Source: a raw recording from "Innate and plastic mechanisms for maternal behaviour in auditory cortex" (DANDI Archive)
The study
The authors image calcium in excitatory or inhibitory neurons of the auditory cortex of female mice while playing pure tones, pup distress calls, or calls morphed faster or slower. They ask how much of the cortex's sensitivity to pup calls is innate, and how experience with pups and oxytocin shape it.

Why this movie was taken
It is a baseline recording from a pup-naive virgin female (C57BL/6), before co-housing with a mother and litter; the same mouse was also recorded at later stages. In vivo two-photon imaging of a calcium indicator (not named) in excitatory neurons; a cell brightens as calcium rises with firing. Prototypical calls (most common interval between syllables; j8a) and non-prototypical calls (j1a, j3a) were played, but sound times are not stored, so no change can be tied to a given call. One grey panel, 232 frames about 0.26 s apart (3.9 Hz), 59 s cut from a recording of about 5 min. Running mean of 3 frames (0.8 s) and slight smoothing blur fast events; fixed contrast; no motion or bleaching correction. Scale not recorded; the picture may be rotated or mirrored.

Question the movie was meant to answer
Do excitatory neurons in a pup-naive female's auditory cortex change in brightness during a session with pup calls, and if so which cells and when?

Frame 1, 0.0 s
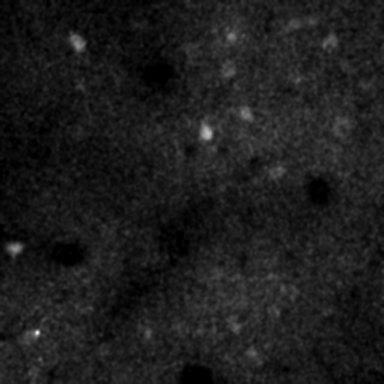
Excitatory neurons in the auditory cortex of a pup-naive female are mostly dim here, with a few bright cell bodies scattered through a faint haze of neuropil, the mesh of dendrites and axons between them. When such a neuron fires, voltage-gated channels admit calcium, the indicator binds it and the soma brightens; pumps and buffers then clear the calcium, and the signal falls over a fraction of a second to seconds. Sound reaches these cells through thalamic and intracortical synapses, while local inhibition, unlabelled here, limits how many fire. In other cortical recordings sparse firing is typical, so the session asks which neurons respond around pup calls before any maternal experience.

Four or five somata stand out, but one frame cannot separate recent firing from high resting calcium or strong indicator expression. Evenly filled somata may carry indicator in the nucleus, sometimes a sign of overexpression, whereas a few fainter ones look ring-like, as expected when it stays in the cytoplasm. The tiny intense spot beside a dim soma is too small for a cell body, and could be a process or an indicator or lipofuscin aggregate. The sharp dark holes are probably blood vessels crossing the plane, and the diffuse dark band the shadow of a vessel above.

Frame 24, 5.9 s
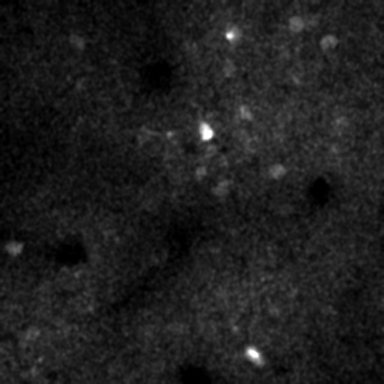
Individual excitatory neurons fire in separate bouts here, so some of the brightness at the start was activity rather than fixed expression. The upper-left neuron peaks near 1 s and fades over about 4 s, as expected when firing stops and calcium is cleared. The central neuron dips, brightens at 2–3 s, fades and then reaches its brightest at 5.9 s, suggesting repeated bursts. A soma near the top edge lights up at 4.9 s and has largely fallen a second later.

Between 4.9 and 5.9 s the lower neuron rises steeply with the central cell, and by 5.9 s it is already just past its own peak. The small upper spot, faint somata below the central cell and a thin process beside it, probably a dendrite, brighten too. Shared input, from sound or spontaneous network activity, could explain this overlap. Other cells dim or hold steady and the vessels barely move, so a field-wide focus shift is unlikely.

The tiny lower-left spot fades, flares weakly again near 3 s and then fades further. Two separate rises in one place make a stable aggregate less likely and suggest calcium in a small process.

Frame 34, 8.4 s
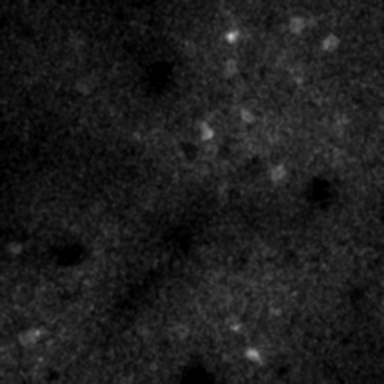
The burst around 5.9 s is ending, and most of the cells that shared it are clearing calcium together. The central and lower neurons decline from 5.9 s to 8.4 s, as expected when firing stops and pumps extrude calcium faster than new spikes admit it. Their peaks may be clipped, so true decay times cannot be read.

Not all cells peaked at once. The neuron just upper-right of the central cell and an elongated soma below it are brightest at 6.4–6.7 s, then fade. A lower-left soma also brightens then, with fine processes, probably dendrites, extending from its neighbourhood. This staggering could mean later recruitment through recurrent synapses or longer firing, but blur and indicator kinetics hide spike order.

One ring-like cell at upper right holds its level, which argues against a global brightness loss. Its ring-like neighbour, which fired at 4.9 s, finishes clearing by about 7.5 s and is rising weakly again by 8.4 s. The left-edge soma dims steadily, as calcium clearance would. A small bright spot reappears at the edge of the lower-left soma by 8.4 s, where one glowed at the start, so it is probably renewed calcium in the same process, though a small focus shift cannot be excluded.

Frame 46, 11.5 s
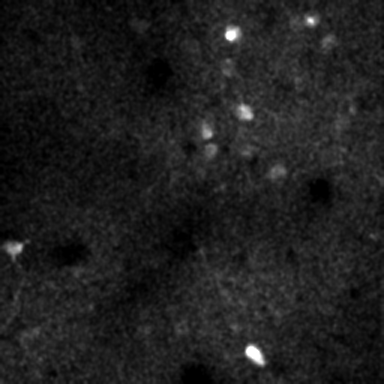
A second bout of firing recruits many of the neurons from the 5.9 s burst, as well as others. The upper neuron begins to rise by 10.0 s, the lower one by 10.5 s, and the central cell and a small upper-right soma are bright at 11.0 s. The neuron upper-right of the central cell and the left-edge soma follow at 11.5 s. In both bouts the neuron upper-right of the central cell lags the central cell, a hint of recurrent recruitment or different inputs, though two bouts and blurred timing cannot establish order.

The small upper spot now fills a soma-sized area, so it is probably a cell body. The left-edge soma brightens together with thin processes below it, as expected if spikes carry calcium into its dendrites; this makes real activity more likely than movement. The lower-left soma fades and does not rejoin.

One upper-right ring-like cell brightens modestly near 8.7–9.2 s and then dims over about two seconds while the others rise, so it probably fired alone and is clearing its calcium. The tissue hardly moves in the plane, so movement does not explain these large, staggered rises. Shared input, auditory or spontaneous, remains possible.

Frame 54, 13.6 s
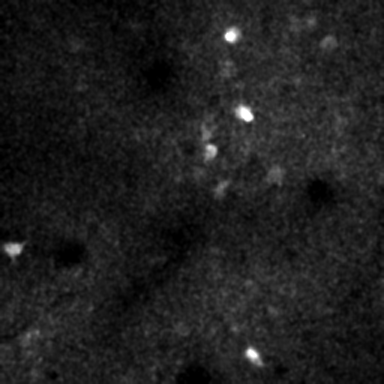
The second bout is breaking up: some neurons clear calcium while a new group near the central cell starts firing. The central cell and the small upper-right soma fade by 12.8 s, and the lower neuron follows, whereas the upper neuron stays bright, so it is probably still firing or its peak is clipped. The left-edge soma peaks around 11.8–12.3 s and then dims with its processes, consistent with clearance in both soma and dendrites.

The neuron upper-right of the central cell brightens at 11.8 s, sags by 12.8 s and rises again by 13.3 s, suggesting renewed spiking. The soma directly below the central cell jumps at the same time, and the elongated soma farther down follows by 13.6 s. That elongated soma also lit up late in the first bout alongside the upper-right neighbour, hinting at shared input or recurrent coupling. The soma below the central cell brightens as a crescent, suggesting its indicator is kept out of the nucleus. A slight field shift cannot explain these opposing changes between neighbours.

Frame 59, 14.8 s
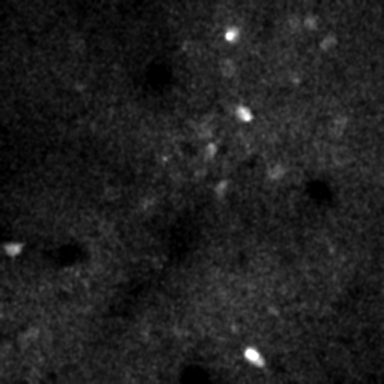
The late-recruited group near the central cell is now clearing calcium, while the lower neuron fires again. The crescent-shaped soma below the central cell dims steadily from 13.6 s to 14.8 s, only about a second after it jumped, consistent with a short burst followed by calcium extrusion. Its upper-right neighbour stays near the display limit until about 14.3 s and then dims, suggesting a longer burst or a higher, clipped peak. The elongated soma holds until about 14.3 s before weakening.

The lower neuron, which was fading at 12.8 s, brightens gradually through 14.8 s while the central cell stays faint. In both earlier bouts these two were active together, so their pairing is not fixed; the lower neuron probably also receives separate input or bursts on its own.

The vessel edges sharpen slightly, so a small focus shift may exaggerate the crescent cell's narrowing, though the gradual, opposite trends among cells favour real activity.

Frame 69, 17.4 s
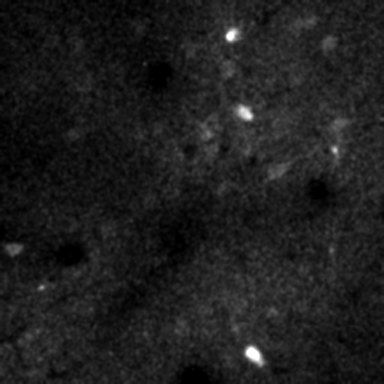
The late group near the central cell finishes clearing its calcium while the lower neuron keeps firing. The crescent-shaped and elongated somata sink almost into the neuropil by 16.9 s, so neither burst was renewed. The left-edge soma dims more slowly. The upper neuron dips until about 15.4 s and brightens again by 16.1 s while the late group falls, so its long brightness probably includes renewed spiking rather than only high resting calcium.

Thin processes above the lower neuron stand out at 15.4–15.6 s, while its soma is very bright, and are lost by about 16.1 s. They may be its dendrites filling with calcium during strong spiking, though no connection to the soma can be traced. A compact spot below the left-edge soma flares near 16.9 s and fades within about a second, perhaps local calcium in a process.

The central cell's upper-right neighbour dims until about 16.9 s, then brightens again at 17.4 s, suggesting new spikes. At the same moment a compact spot and fine processes appear near the right-hand vessel, and a nearby soma shows an extension toward them. This could be local dendritic calcium, but their sudden joint appearance also fits a small focus shift exposing different processes.

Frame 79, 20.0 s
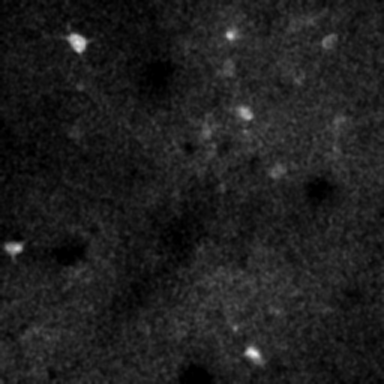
Activity shifts to the left side of the field: the upper-left neuron, probably the one that peaked near 1 s, fires again while several earlier-active cells clear calcium. It is barely visible at 18.2 s, clearly bright by 18.7 s and brighter still at 20.0 s, so spiking probably continues beyond a single brief burst. Short processes radiate from its soma as it brightens, probably proximal dendrites filling with calcium. The left-edge soma also rises from 18.7 s, after dimming until about 18.2 s, so the two may share input, whether auditory or spontaneous.

Meanwhile the central cell's upper-right neighbour dims from about 18.7 s, and the lower neuron eases from its plateau by 19.2 s. The upper neuron also falls, so its long brightness was at least partly activity rather than fixed resting signal.

The spot near the right-hand vessel fades by 19.2 s as the nearby soma loses its extension, which keeps a small focus shift plausible there.

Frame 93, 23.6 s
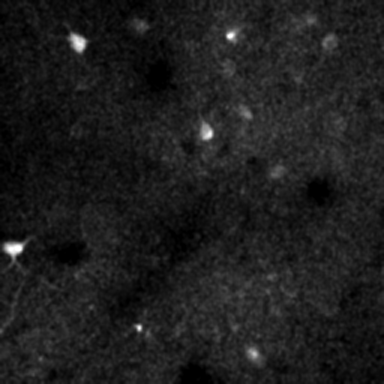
After a lull of about two seconds, a third joint bout of firing begins. Until about 21.8 s the upper-left and left-edge neurons and the central cell's upper-right neighbour clear calcium, and the lower neuron fades too. The upper-left and central cells start to rise at 22.3 s and are bright by 23.0 s. The left-edge soma jumps by 23.0 s and is brightest at 23.6 s. A faint soma near the top edge joins as well.

The left-edge cell's forked processes emerge as its soma brightens, and a longer thread appears below. This probably reflects spikes invading the dendrites and opening calcium channels there, though the thread cannot be traced to the soma and a small focus shift may help reveal it.

The lower neuron, active in both earlier bouts, keeps dimming, and the upper-right neighbour has not yet followed the central cell. Shared input, auditory or spontaneous, thus seems to recruit a changing subset. The compact lower-left spot that brightens from 23.0 s could be a process or a soma edge.

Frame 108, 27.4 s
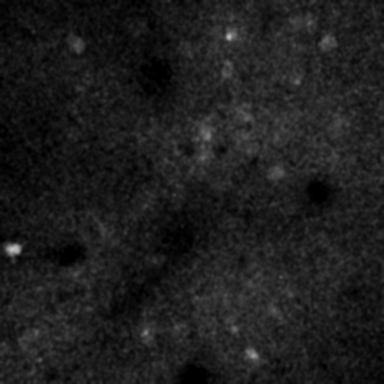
The third bout is ending, and most of its cells clear calcium together without visible renewed firing. The central cell stays bright until 24.1 s, then sinks toward the neuropil by 27.4 s, while the upper-left neuron fades steadily. The left-edge soma falls more slowly, but its long thread is gone by 24.1 s and its forks fade soon after. Thin dendrites can clear calcium faster than a soma because of their high surface-to-volume ratio, though a small focus shift could also hide the thread.

The lower neuron does join late, brightening at 24.1–24.8 s before fading. As the central cell declines, a narrow body just below it brightens modestly around 25.6 s. It lies beside the crescent-shaped soma, which stays dim, so it is probably another cell or a process running past it. The upper-right neighbour never follows, which weakens the idea that it regularly lags the central cell.

At lower left, the first spot fades by 24.1 s and a second, slightly displaced one flares at 24.8 s with a thin process, then dims. These may be separate active processes or one structure moving through focus.

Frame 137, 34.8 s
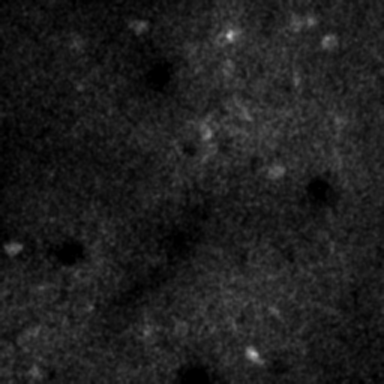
Firing is now staggered across small groups rather than forming another joint bout. The lower neuron brightens strongly by 28.7 s, sags near 29.7 s, climbs again to an even higher level at 32.0–32.3 s and then clears calcium, while the central cell stays dim throughout. This strengthens the idea that the lower neuron can burst on its own input, here probably in two successive bouts. A top-edge soma also lights up by 28.7 s but is fading by 32.3 s.

The ring-like soma of the upper-right pair peaks around 30.0 s; its neighbour brightens by 32.3 s as the first cell declines. Even adjacent excitatory neurons thus fire at different times, perhaps from different inputs.

A tiny lower-left spot flares near 30.5 s where one glowed at the start. At 32.3 s a separate small lower-left cell flares with processes radiating in several directions, fading by 33.5 s. Spikes probably carried calcium into its basal dendrites, though a brief focus shift could reveal them too. The left-edge and upper-left neurons continue to dim, with no sign of renewed bursts.

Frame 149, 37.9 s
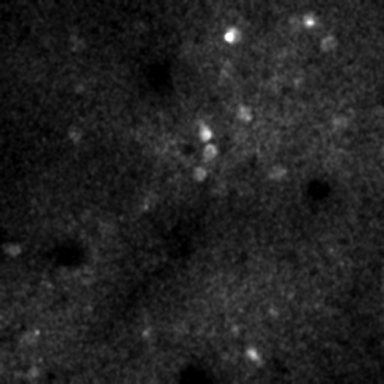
The central cell fires again after about ten quiet seconds, and a local group around it becomes active about 2.5 s later. The central soma jumps from near-background at 34.8 s to intense brightness at 35.3 s, then fades slowly, as expected for a strong burst followed by calcium clearance. A row of tiny spots beside it is clearest at 35.8–36.4 s and fades by 37.4 s; these could be pieces of a dendrite or axon crossing the plane, though their owner is unknown.

The upper neuron instead builds up to the display limit by about 36.9 s, suggesting repeated spiking. A small lower-left cell or process flares briefly near 36 s, and a faint soma far to the left at 36.6–37.4 s.

At 37.9 s the ring-like soma below the central cell, a compact soma just beyond it and the upper-right neighbour brighten together, while a small upper-right soma rises from 37.4 s. The ring-like cell and the upper-right neighbour also fired together at 13.6 s, which hints at shared input or coupling between them. The compact soma is not the elongated one that joined them then, so the group has a changed membership, and nothing here shows that the central cell drives it.

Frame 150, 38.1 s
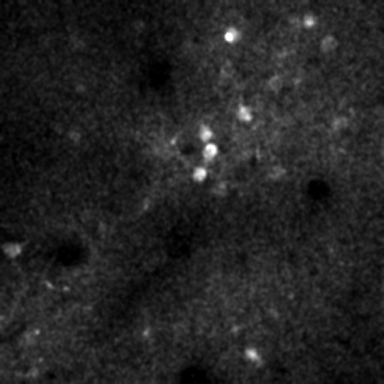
The local group around the central cell is still gaining calcium, and the neuropil around it now lights up too, so the firing that began by 37.9 s probably belongs to a strong, near-synchronous network event. In a single frame step, the ring-like soma directly below the central cell, the compact soma beyond it and the upper-right neighbour all brighten markedly, while the central cell, between them, does not rise. Such unequal changes in touching neighbours favour real spiking over a focus change. The three-frame average smears a sudden rise across several frames, so any order within the trio is hidden. The lower cell's bright rim around a dimmer centre again suggests indicator kept out of the nucleus.

The haze between cells brightens most around the trio, across the upper right and at lower left, but hardly at all at lower right. In other cortical work neuropil fluorescence reflects local network activity (PMC6664352), so many unresolved dendrites and axons are probably active together. The left-edge soma rises as well, with a curved process and spots appearing below it. A small focus shift may add to the weakest of these changes but does not explain a regional glow.

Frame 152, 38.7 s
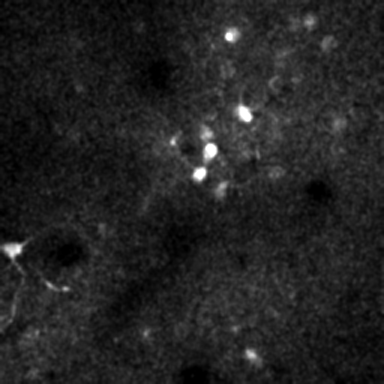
The burst reaches its height and spans two separated groups, the trio around the central cell and the left-edge neuron, which suggests shared input, auditory or spontaneous. The neuropil glow peaks at 38.4 s and is already easing at 38.7 s, so the wider volley of activity in dendrites and axons was brief, as synchronous input or local recurrent firing would be. The trio reaches the display limit by 38.4–38.7 s, hiding the ring in the cell below the central one, and the fainter elongated soma just beyond the lowest of the three rises too. The central cell and the small upper-right soma keep dimming as they clear calcium.

The left-edge soma climbs through both steps, and its dendrites fill in along with it. One descending thread can now be followed from the soma's base, so the earlier doubt about such a thread's owner is largely resolved. Spikes invading the dendrites and opening calcium channels there probably explain this, although synaptic input could contribute. A curved segment nearby also brightens but has no clear link to the soma.

The upper-right neighbour likewise shows a thin process. A small focus shift may help expose some of these processes.

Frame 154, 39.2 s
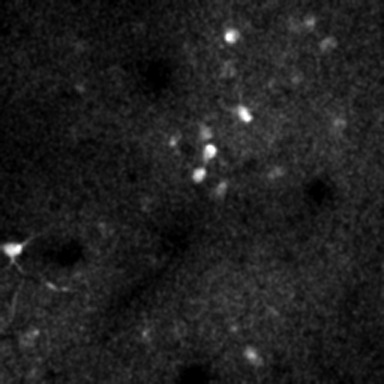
The joint burst has passed its peak, and the local group is starting to clear calcium while the left-edge soma holds its signal. The neuropil glow falls most of the way back by 39.2 s, so the wider volley lasted little more than a second. The lowest cell of the trio drops below the display limit by 39.2 s, and the elongated soma just beyond it dims too. The ring-like cell below the central one and the upper-right neighbour shrink only at their saturated cores, so their firing has probably stopped or slowed, but clipping hides how far they have fallen. The central cell continues its slow decline.

The left-edge soma stays intense as its descending dendrite fades and breaks into pieces, and the curved segment nearby weakens as well. Faster calcium clearance in thin dendrites would produce this split. However, the arc-like profile in the upper right also fades, and the upper-right neighbour loses its upward process as a faint sideways one appears, so a small focus shift may contribute.

The upper neuron's clipped core narrows slightly, so it too is probably losing calcium rather than joining the burst.

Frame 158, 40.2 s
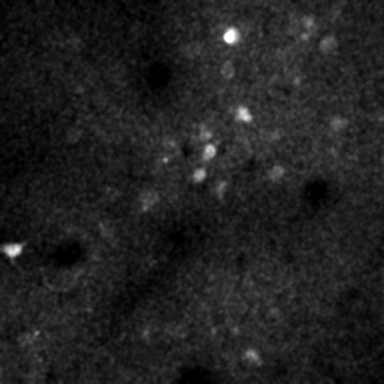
The joint burst is now in its clearance phase: the trio around the central cell loses calcium step by step from 39.2 s to 40.2 s, with no sign of renewed spiking. The cell just below the central one drops off the display limit and its rim reappears around a dimmer centre, so the filled look at the peak was clipping, and its indicator is probably still kept out of the nucleus. The upper-right neighbour also fades and loses its fine processes. The left-edge soma dims only slightly, whereas its descending dendrite is nearly gone by 39.7 s and the curved segment by 39.9 s, as faster dendritic clearance would produce.

While these cells decline, a second, weaker wave begins. From about 39.9 s the neuropil brightens again, more faintly than at 38 s. A dim soma to the left of the trio, next to the dark band, lights up, and the upper neuron's saturated core widens, suggesting renewed input to other cells. A small focus shift probably contributes: from 39.7 s a faint soma below the upper neuron resolves into a ring, and the vessels look sharper. The same shift could explain the new spot left of the central cell.

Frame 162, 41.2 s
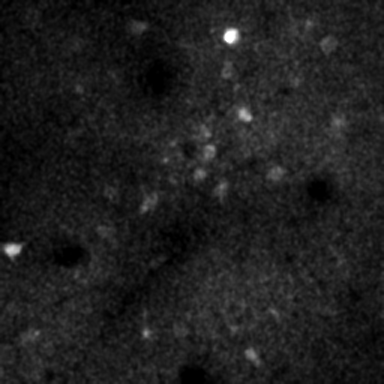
The trio around the central cell keeps clearing calcium with no sign of renewed spiking, so the burst near 38 s was probably a single event. From 40.2 s to 41.2 s, the ring-like cell below the central one fades steadily and its rim now surrounds a clearly dimmer centre, while the lowest of the three sinks toward the neuropil. The upper-right neighbour and left-edge soma fall more slowly, which could mean a larger calcium load, slower extrusion or some residual firing. The upper neuron remains clipped, so its firing cannot be followed.

Two weak signals appear away from this group at 41.0 s: a soma near the top edge, and a small lower-left spot that brightens further by 41.2 s with a thin process rising from it. They could be new firing and a calcium-filled dendrite. However, vessel outlines change and the faint ring below the upper neuron changes shape, so a small focus shift may be exposing them instead.

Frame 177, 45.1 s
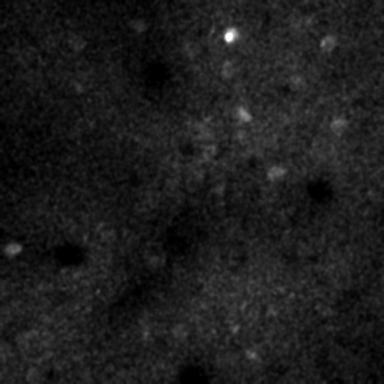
The network falls quiet: most excitatory neurons active in the last burst clear calcium, and no new joint bout starts. The trio around the central cell sinks almost to neuropil by 43.8–45.1 s, though the upper-right neighbour keeps a moderate signal. The left-edge soma dims steadily over about four seconds and changes from a pointed to an oval outline, as expected if its dendrite bases have cleared before the soma. The lower neuron stays moderately bright until about 42.5 s, then fades, and the upper neuron's clipped core shrinks by 45.1 s, suggesting its firing has slowed too.

The ring-like cells at upper right and the soma beside the right-hand vessel hold their signal, which argues against bleaching or a field-wide focus loss.

Two tiny lower-left spots flare separately, one peaking near 42.0 s and another, below the left-edge soma, at 42.5–43.0 s. They could be local calcium in dendrites or axons, or processes drifting briefly through focus.

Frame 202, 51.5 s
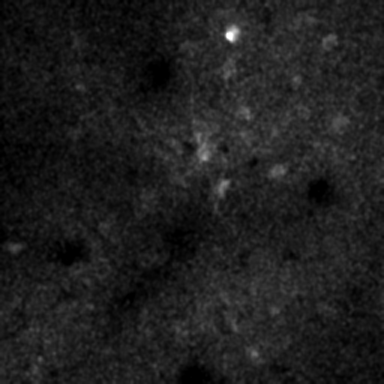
The quiet period gives way to a small local burst at 51.5 s: a narrow body below the central cell and the elongated soma farther down gain calcium together, so they probably fired nearly together. The narrow body lies about half a soma width beside the ring-like cell that fired at 13.6 s and 38 s. That ring-like cell stays dim, so this is probably an overlapping neighbour, or a thick process running past it. The upper-right neighbour, which joined the elongated soma near 13.6 s and 38 s, also stays dim after fading since about 47 s. The elongated soma thus fires with different partners, perhaps because it draws on several inputs.

The elongated soma also fires alone, brightening at 47.1 s and fading by 49.4 s. A soma on the left is brightest at 48.6–48.9 s and fades afterwards, while the left-edge soma goes on clearing calcium. The upper neuron sags near 47 s, recovers by 49.2 s, sags again and rises by 51.5 s, as expected for repeated bursts.

At 51.5 s a short branch rises from the narrow body and a fainter thread continues beyond it. Calcium entering a dendrite during spiking would explain the branch, but the thread cannot be traced to it, and a small focus shift may help expose both.

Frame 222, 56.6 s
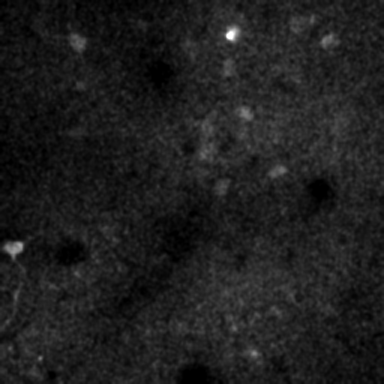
The small central burst ends, and firing shifts to the left of the field. The narrow body below the central cell peaks at 52.2 s and then clears its calcium over about three seconds, while the elongated soma farther down has sunk nearly to neuropil by 54.0 s. The central cell's upper-right neighbour, dim until then, brightens at 55.8–56.6 s, and the elongated soma rises weakly with it while the narrow body does not. These two thus fire together again, this time without the third. The upper neuron dips until 54.0 s and jumps by 54.8 s, another separate burst.

The left-edge soma stays dim until about 56.1 s, then jumps by 56.6 s, as expected for a fresh burst. A long process lights up with it and can be followed continuously from the pointed soma base, confirming that this cell owns the descending thread. Spikes probably invade it and open calcium channels, although slight refocusing may help reveal its length. The upper-left neuron, faintly visible from 54.0 s, also brightens at 56.6 s. These two rose together near 18.7 s and 23 s, so a recurring shared input, auditory or spontaneous, is plausible.

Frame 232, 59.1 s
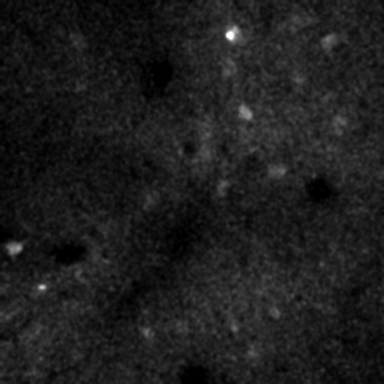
The left-side burst ends, and the left-edge neuron clears calcium from its long process well before its soma. The soma is brightest around 57.1–57.3 s and declines slowly through 59.1 s, whereas most of the descending process is lost by 57.6 s. Faster extrusion from a thin process fits, though small focus shifts could hasten its loss. The upper-left neuron also fades, nearly to neuropil by 57.9 s.

Firing then passes to scattered cells. A small lower-left cell flares at 57.9 s with a short process above it, then dims. A faint soma left of the central group rises by 57.9–58.4 s and fades. The central cell's upper-right neighbour brightens over the same period, joined by a modest rise in the elongated soma and another in the upper neuron, then partly declines by 59.1 s. Part of the central group thus fires together once more, while the cells directly below the central one stay dim. A compact spot below the left-edge soma, faint at 58.6 s, is bright at 59.1 s; similar flares occurred at this place near 17 s and 43 s, so it is more likely a calcium-filled process than one drifting into focus.

The clip thus shows intermittent firing in changing subsets of this naive female's neurons, but cannot tie it to calls.

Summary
Excitatory neurons in this pup-naive female's auditory cortex fire in intermittent bouts, with calcium rising during spiking and falling over seconds as it is cleared. Joint bouts peak near 5.9 s, 10–11.5 s and 23 s, each recruiting a different mix of central, lower, upper and left-side cells. A late group around the central cell fires near 13.6 s. The lower neuron often bursts apart from the central cell, as at 14.8 s and twice between 28.7 and 32.3 s. The central cell fires at 35.3 s. The strongest event follows near 38 s, when its neighbours and the left-edge neuron fire and the neuropil itself brightens over much of the field for about a second, with a weaker wave near 40 s. Most participants clear their calcium by about 45 s. A small central burst at 51.5 s and a left-side one at 56.6 s follow, then scattered firing.

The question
Partly. Excitatory neurons clearly change brightness, as unequal and opposite trends in neighbours show. The central cell's upper-right neighbour is bright at 14.8 s, nearly lost at 34.8 s and bright again at 40.2 s. The lower neuron is intense at 14.8 s but nearly gone by 59.1 s. The soma beside the right-hand vessel stays fairly steady, arguing against a general brightness change.

The movie cannot show whether calls caused any event, since sound times are missing, nor compare prototypical with non-prototypical calls. Small focus shifts weaken claims about faint cells and spots, display clipping hides peaks, and averaging hides spike order.

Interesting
1. Neighbouring neurons fire in overlapping but changing groups. The elongated soma fires with the upper-right neighbour and the ring-like cell below the central one near 13.6 s and 38 s, alone at 47.1 s, with a different body beside the ring-like cell at 51.5 s, and weakly with the upper-right neighbour near 56 s and 58 s. This could reflect shared inputs in different combinations. The changing membership is fairly sure; its cause is not. Repeated call trials, silent periods and shuffled-time correlations would test it.

2. The neuropil glow near 38 s is the largest in the clip, strongest around the trio and weak at lower right, so it is regional activity rather than a general brightness change. A comparable pulse appears in another baseline recording of the same field, so such volleys recur. Call-evoked input, spontaneous synchrony or a brain-state change could each cause them; aligning the pulses with sound and movement records would tell.

3. The left-edge neuron's descending process lights up with its soma near 38.7 s and 56.6 s, then fades much sooner. A second after the first peak the soma keeps about three quarters of its displayed rise, the process less than a quarter. Spikes may invade a dendrite that clears calcium quickly. Ownership is likely, but clearance speed is uncertain because focus may shift. Fast volumetric imaging with a calcium-independent marker would separate them.

4. The upper neuron is bright far longer than most, yet it falls close to its starting level near 33 s and rises again and again, as at 35–37, 40, 49 and 54.8 s. High expression alone cannot explain this; repeated bursts with slow clearance could. Cell-attached recording during unclipped imaging would tell.

